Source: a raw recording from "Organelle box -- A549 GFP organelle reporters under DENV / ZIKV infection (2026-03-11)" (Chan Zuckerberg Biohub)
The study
Live human lung adenocarcinoma A549 cells, each well carrying one GFP-tagged organelle marker, were imaged in 3D every 6 h on a spinning-disk confocal, uninfected (two replicate wells) or infected with dengue or Zika virus. The collection allows organelles to be compared across these conditions.

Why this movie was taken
It is one field of an uninfected control well (B6), one of 17 control fields with this marker (wells A6 and B6); it was not chosen for what it shows. Left: GFP-tagged GOLGA2, a Golgi apparatus marker, as a maximum projection that may not span the cells' whole depth, shown with gamma 0.7 and fixed contrast; the brightest parts can saturate. Right: label-free phase of the same field, one plane, reconstructed from brightfield. Scale 0.353 µm per pixel. Only 4 frames, at 0, 6, 12 and 18 h after the first; in the infected wells, filming began a few hours after virus was added. Cells can move, divide or detach unseen between frames. There is no nuclear or infection channel, and no correction for bleaching, drift or focus. Fields of one well may overlap and are not independent replicates.

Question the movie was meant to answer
Without virus, how do the GOLGA2 signal and the cells look over 18 h, as a baseline for the infected wells?

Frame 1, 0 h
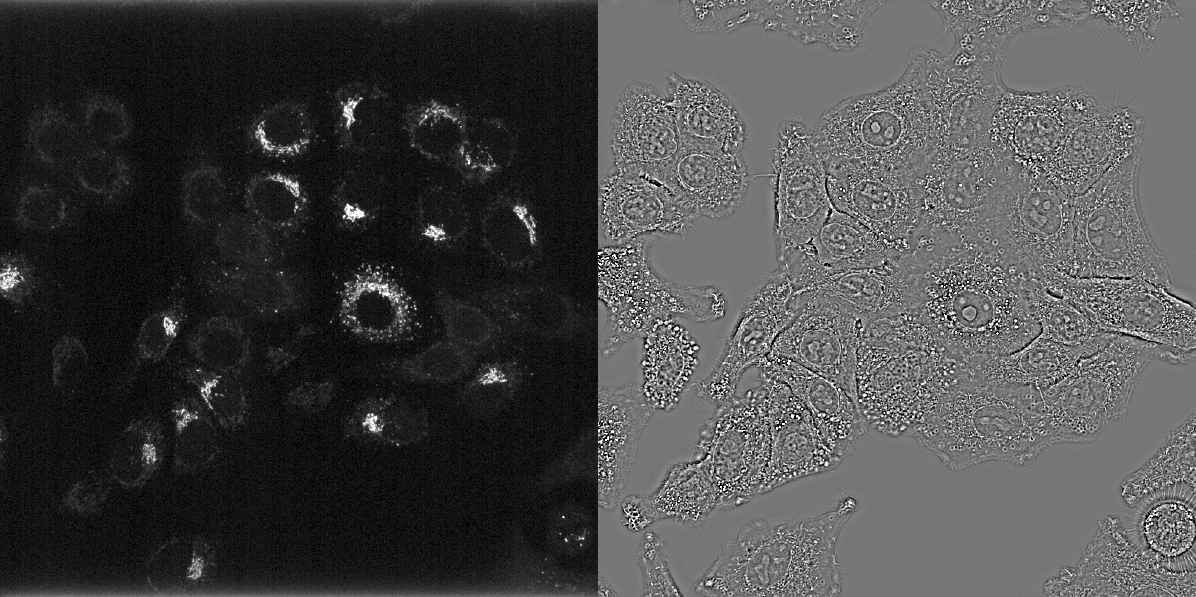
GOLGA2 (GM130) is a golgin on the cis face of the Golgi, where cargo arrives from the ER. From other work, it helps tether incoming vesicles and, with GRASP65 and p115, supports the linking of stacks into a ribbon (PMC8581157), which dynein gathers along microtubules near the centrosome. Dengue and Zika virus replicate on ER membranes and mature through the Golgi, so this well shows how the organelle varies without virus.

The A549 cells grow as spread epithelial islands with free edges, their nuclei and nucleoli clear in phase. Most cells with strong GOLGA2 signal hold it in a compact cluster on one side of the nucleus, as expected of an interphase ribbon; others stretch it into a crescent along the nuclear rim. One large, granule-rich cell in the central island instead surrounds its nucleus with many separate puncta, about three times denser in one quadrant than in the sparsest, so a dispersed Golgi can occur without infection; stress, high tagged-protein expression or altered microtubules could explain it. Many neighbours show only a faint perinuclear haze, probably from low expression of the tag or Golgi outside the projected depth. A rounded cell at the field's edge, about 17 µm across, carries scattered GOLGA2 spots and is moored all round by radial retraction fibres. That is probably mitotic rounding with Golgi breakdown, but without a chromosome marker detachment or death cannot be excluded.

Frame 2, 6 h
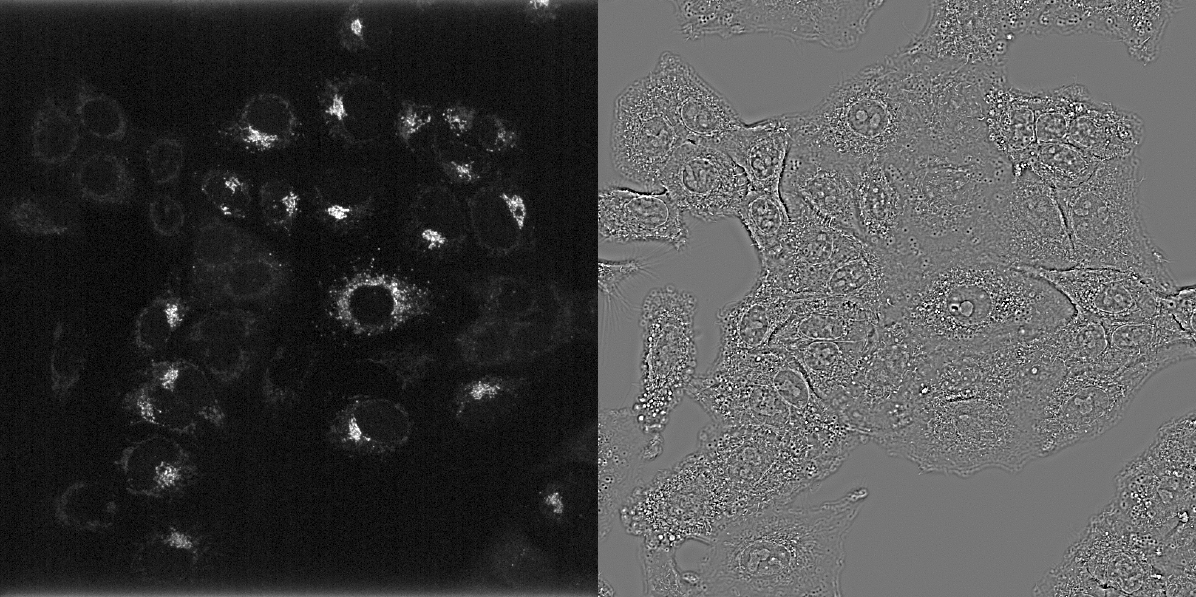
The untreated cells keep growing, and the Golgi appears to be inherited and rebuilt through division. At the free edge of the central island, two adjacent, strongly labelled cells have become four small cells, each with its own GOLGA2 cluster; the cell beside them keeps its crescent Golgi. On the other side of the island, a different crescent-bearing cell is replaced by two cells, one with two separate clusters, probably a ribbon still reassembling. Two faint cells, one at the island's edge and one further inside, likewise give way to pairs of equally faint nuclei, as expected if daughters inherit a similar tag level. These lineages are inferred, because no division was caught.

The rounded cell has gone; spread cells and a single compact cluster lie there now. If that cluster belongs to it, the cell survived and regathered its Golgi, but no labelled sister is visible and it could equally have detached. The large cell still surrounds an intact nucleus with puncta, again denser on one side, so its dispersal is lasting rather than mitotic. Other ribbons stay juxtanuclear while changing shape. The left island has spread into contact with the central one, and cell-free area falls from about 28% to 22% of the field. The bright cell at the left margin is no longer identifiable, possibly having migrated out.

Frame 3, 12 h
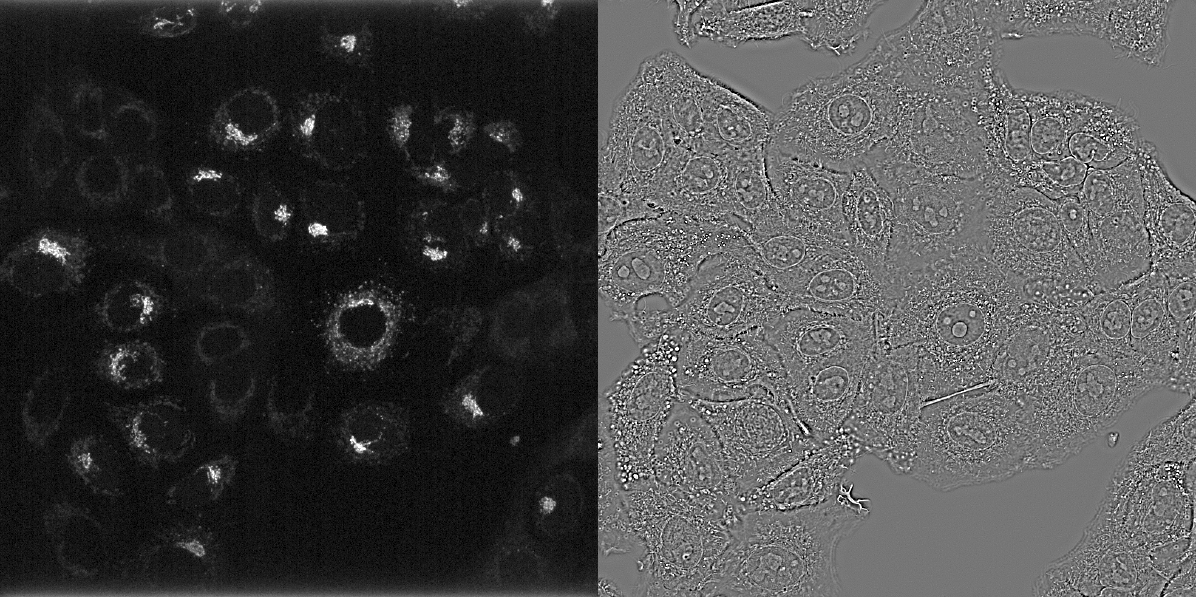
The Golgi is consolidating in some cells without any treatment. The cell that held two separate GOLGA2 clusters has one compact juxtanuclear cluster, supporting the idea that its ribbon was still reassembling, probably by dynein-driven gathering and golgin-assisted linking. The large cell goes the other way. Its puncta, about three times denser in one quadrant than in the sparsest at 0 and 6 h, now encircle the intact nucleus almost evenly, although a thin arc still hugs one side of the nuclear rim. Its Golgi is therefore not regathering; it is as dispersed as before and less polarised, or the projection catches it differently.

Where one cell held a bright crescent beside the four small cells, two nuclei now lie, each with its own compact cluster, and a small third nucleus next to them has a cluster too. Division is therefore more likely than ribbon fragmentation within one cell, though the third nucleus is unexplained: it could be a multipolar division or a cell that moved in. In the lower left group, four strongly labelled cells have become five, so one probably divided or another moved in. The four small cells keep their Golgi clusters.

A strongly labelled cell has entered from the left margin, perhaps the one lost earlier. Spreading cells have closed much of the gap there, and cell-free area is down to about 14% of the field. The lower free edge remains open.

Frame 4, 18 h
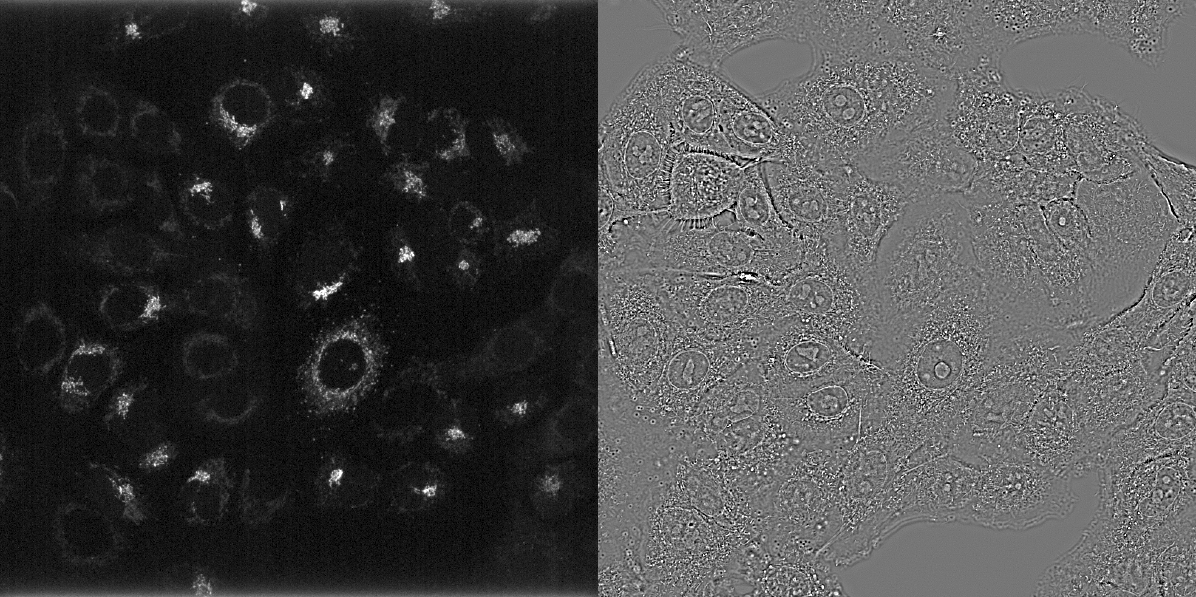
The uninfected Golgi keeps being remodelled in both directions while the population grows. At the lower free edge, one labelled cell has given way to two small neighbours, each with a compact GOLGA2 cluster, and the labelled cell beside it is also followed by two clusters, though only one nucleus is clear there. In the lower left, a broad, speckled Golgi beside one large nucleus is replaced by two nuclei with a boundary between them and a cluster on either side, also suggesting division and ribbon rebuilding. In the upper part of the island, two clusters lie where one large nucleus had one. None of these mitoses was caught, but one cell in the faint left island now looks close to it: it has contracted between taut retraction fibres and its nucleoli are no longer distinct, while its weak GOLGA2 signal remains around the nucleus. Early mitotic rounding is likely; detachment is possible.

Other ribbons loosen: one lower-left cell now has GOLGA2 patches on two sides of a single nucleus, and the sister of the cell whose Golgi had consolidated by 12 h has split its compact cluster to flank its nucleus. G2 unlinking, known from other work to precede mitosis (PMC13025926), interphase stretching or a changed projection could each explain this.

The large cell's puncta still encircle its intact nucleus, as evenly as at 12 h. The strongly labelled left-margin cell is no longer identifiable. Spreading cells narrow the lower gap, leaving about 9% of the field cell-free. Dispersed or split Golgi is therefore part of this field's virus-free baseline.

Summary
GOLGA2 sits on the cis-Golgi, where golgins help tether incoming vesicles and link stacks, while dynein gathers them along microtubules near the centrosome. This machinery was inferred from other work; the movie shows only where the Golgi lies.

At 0 h most strongly labelled A549 cells held a compact cluster or crescent beside the nucleus, while many neighbours were faint. By 6 h two labelled cells had become four small cells, each with its own cluster, a crescent-bearing cell elsewhere in the island had given way to two, one with a split Golgi, and two faint cells had been replaced by faint pairs. The split Golgi was compact by 12 h, consistent with rebuilding after division, although its sister's cluster had split by 18 h. At 12 h another crescent was replaced by separate nuclei with clusters, and by 18 h further pairs had appeared while other ribbons were stretched or divided around one nucleus. One large cell kept perinuclear puncta throughout, one-sided at 0 and 6 h and nearly even around the nucleus at 12 and 18 h. The islands spread and merged, and cell-free area fell from about 28% to 9% of the field. Every division is inferred.

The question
This movie answers the question partly. All four frames show that, without virus, a compact juxtanuclear Golgi is the commonest form among brightly labelled cells, alongside crescents, split clusters and one persistently dispersed Golgi. The cells stay spread, with visible nuclei, and the population becomes more crowded from 0 to 18 h; apart from one rounded cell at 0 h and one contracting cell at 18 h, I see no rounding or widespread loss. Fixed Vero and BHK-21 cells infected with dengue or Zika virus show an expanded GM130 pattern (PMC8648732), but fragmentation in an infected cell would not, alone, indicate infection. Frames 6 h apart cannot separate mitosis from other remodelling or follow migrating cells reliably. One field cannot give the frequency of each form. The GOLGA2 signal of one followed interphase cell fell by about a fifth over 18 h, and bleaching, focus and saturation prevent treating that as biology, so there is no brightness baseline. The other control fields are needed.

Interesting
The large cell kept its Golgi dispersed around an intact nucleus with prominent nucleoli for 18 h, showing no division between frames. It is not unique: two other control fields, one from each well, hold a large binucleate cell and two granule-rich cells that also keep scattered puncta for 18 h. Such cells could be senescent, polyploid or carrying excess tagged GOLGA2, although this one's nucleus, about 15 to 17 µm across, is no larger than some neighbours'. The persistence is clear, the cause a guess; DNA content, p21, SA-β-gal, microtubule staining and total GOLGA2 levels would test it.

Two adjacent cells apparently both divided between 0 and 6 h, and their four presumed daughters stayed together through 18 h. The parents may have been sisters with inherited cell-cycle timing. I am fairly sure of the divisions, unsure of the kinship; frequent imaging with a FUCCI reporter and lineage tracking would test it against chance.

Faint cells lie in neighbouring groups, especially in the left island, and two faint cells gave way to equally faint pairs at 6 h. Tag expression may be inherited clonally, or these Golgi may lie outside the projection. Confidence is moderate; full-depth stacks, antibody staining for total GOLGA2 and sorted clones would distinguish these.

